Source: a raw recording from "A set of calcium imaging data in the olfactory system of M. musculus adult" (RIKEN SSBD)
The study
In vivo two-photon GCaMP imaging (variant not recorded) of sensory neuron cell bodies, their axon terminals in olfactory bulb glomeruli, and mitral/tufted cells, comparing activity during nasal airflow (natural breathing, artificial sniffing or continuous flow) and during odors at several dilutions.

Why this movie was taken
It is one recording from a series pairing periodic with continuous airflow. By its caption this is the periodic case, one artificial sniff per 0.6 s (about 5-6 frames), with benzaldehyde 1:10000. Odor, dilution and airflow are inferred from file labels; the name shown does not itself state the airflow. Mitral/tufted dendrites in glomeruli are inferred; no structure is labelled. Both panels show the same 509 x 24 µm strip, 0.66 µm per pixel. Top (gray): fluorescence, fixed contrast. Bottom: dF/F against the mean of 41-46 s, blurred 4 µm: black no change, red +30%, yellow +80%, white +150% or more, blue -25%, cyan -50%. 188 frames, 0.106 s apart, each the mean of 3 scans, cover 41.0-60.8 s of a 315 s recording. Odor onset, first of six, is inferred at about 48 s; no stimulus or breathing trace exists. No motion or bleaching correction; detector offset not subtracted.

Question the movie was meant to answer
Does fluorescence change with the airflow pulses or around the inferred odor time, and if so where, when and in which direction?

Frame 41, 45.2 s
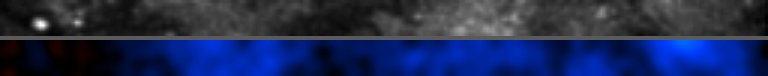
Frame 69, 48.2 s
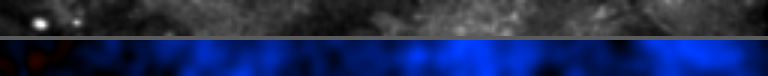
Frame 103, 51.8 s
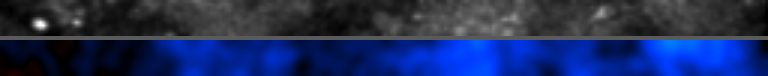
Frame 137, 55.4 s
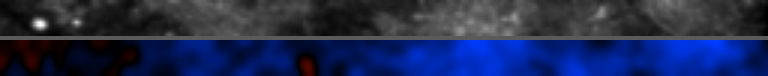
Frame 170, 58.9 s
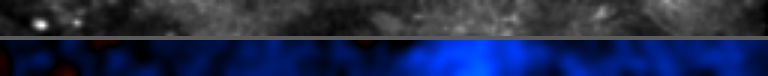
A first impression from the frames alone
The central tuft fires a third, near-normal pulse just after the odor transient; pulse suppression starts only on the next cycle. Seen: after the two large odor peaks the kymograph falls below average at about 49.9-50.0 s. It then shows a clear positive pulse in frames 87-88 (about 50.1-50.3 s), as bright as the stronger pre-odor pulses. The next peaks, near 50.8 and 51.3 s, only reach about average, and recovery takes seconds. The notes record the fall below average by 50.0 s but not this pulse. Inference: receptor adaptation that follows odor drive directly should already shrink the 50.2 s pulse. A late, steplike onset fits delayed circuit inhibition, slow GABA-B presynaptic inhibition or a slow afterhyperpolarization. It would also fit residual odor boosting one already depressed pulse.

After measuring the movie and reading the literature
One bulb patch keeps one pulse after odor
After one odor presentation, one of four measured patches of a mouse's olfactory bulb gave one more airflow pulse of about normal size before its pulses shrank; a neighbor was already suppressed on that pulse, and the recording cannot tell late suppression from a little leftover odor.

The tests that would decide this cannot be run: the files hold one of six presentations, no odor or airflow record, no sensory-terminal imaging of this protocol and no drug. What follows is 1 of 4 tufts in 1 of 1 event.

The presumed mitral/tufted tufts pulse every 0.60 s, as the stated artificial sniff should make them. Two large odor responses peak near frames 77 and 82. In the central tuft the next pulse reaches 0.28, like the pre-odor pulses (0.25 +/- 0.05, 12 cycles), and the following two reach only 0.08 and 0.09. Corrected for calcium decay, its gain is 1.02-1.06, then 0.72. None of 27 ordinary cycle-to-cycle drops is that large. Columns across the tuft and the separate dF/F panel agree.

I first suspected that a suppressed pulse was merely lifted by the decaying odor signal. Simulation went against that: none of 400 runs at each decay constant reproduced the observed peak or gain. The pulse therefore needs near-normal phasic drive, under an assumed linear decay.

Other measurements limit the claim. The trough-to-peak rise is 0.37, below all 12 pre-odor rises. Mean drive across that cycle is already reduced. A normal pulse plus tail leaves frames 88-90 too low, and a time-shifted fit gives gain 0.90. So the pulse is spared but the level is not.

The neighbors differ. The right tuft is most suppressed on this very pulse (0.51-0.53), the left is not clearly suppressed, and the centre-right is low and noisy. A delay common to the bulb is excluded in this event.

Two explanations remain. A small third phase of odor drive may top up a pulse already entering suppression (about 45%). Under continuous airflow the left tuft shows such a bump; the central and right tufts do not. Or suppression truly starts one cycle late in this tuft (about 35%). The mechanism, whether receptor adaptation, circuit inhibition, GABA-B or afterhyperpolarization, is untested.

Processing is an unlikely cause. Each frame averages three scans and each cycle has under six frames, so peak height depends on sampling phase; the simulation kept the frame rate and phase and did not turn a suppressed pulse into a normal one, though it did not model the three-scan averaging separately. The single-strip excerpt does hide the other presentations and tissue outside it. Motion, duplicates and saturation do not explain it.

The likely source paper could not be opened. The nearest opened, PMC8059884, already describes glomerulus-specific offsets and suppression. Only the first air pulse after odor is left as possibly new.

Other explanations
1. Suppression of the pulse truly begins one cycle late in the central tuft (circuit inhibition, GABA-B, afterhyperpolarization), about 35%. For: the gain step 1.05 to 0.72 exceeds all 27 ordinary cycle-to-cycle changes, is uniform in the tuft, and there is no third odor bump there under continuous flow. Against: mean drive is already down; the right tuft is suppressed at once and the left not clearly at all, so no common delay; one event. PMC8578712 found that suppressive responses persist with a GABA-B blocker, but during odor.

2. Chance or limits of the decay model, about 17%. The third peak rests mainly on frame 87 and a time-shifted fit gives 0.90. A true gain of 1.0 gives 1.05 or more in 21-39% of simulated runs, so the estimate is compatible with normal. Against: 0 of 27 comparable drops.

3. Processing or motion, about 3%. No duplicate frames, motion no more than 0.5 px, no saturated pixels at frames 86-90.

Receptor adaptation is not an exclusive rival: it could cause the suppression under the best explanation. It is untested.

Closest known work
Nearest opened: PMC8059884 (passages). Same: glomerulus- and odor-specific time courses of glutamate and calcium, including slow return after odor offset, and suppression usually matched by reduced input. Left as new: the size of the first air-driven pulse after odor, and its difference between neighboring tufts, in one event; not found in the passages read.

PMC8578712 (passages opened): artificial inhalation, adaptation over odor inhalations, suppression persisting with a GABA-B blocker. Differs: during odor.

PMC6597857 (passages opened): artificial inhalation, clean-air excitation and suppression. Differs: single inhalations at 0.25 Hz.

PMC5719977 (passages opened): mitral cells adapt to 40 s background odor. Differs: far longer odor.

PMC4585128 (not opened): habituation after 30 s odor, attributed in its title to reduced peripheral input.

PMC13116878 (passages opened): cites airflow-driven responses in about 50% of glomeruli.

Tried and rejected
Calcium tail plus a suppressed pulse as a full account: rejected by simulation, although a simple tail fitted at frame 86 had favored it for frames 88-90. Tail plus a fully normal pulse: also a poor fit at frames 88-90. Pulse timing as a sign of residual odor: shift -0.1 frame, pre-odor SD 0.09, uninformative. Third odor bump under continuous flow: left yes, central and right no. Motion, duplicates, saturation at the pulse: not the cause; up to 5% of central pixels saturate at the odor peak itself. One script failed on syntax.

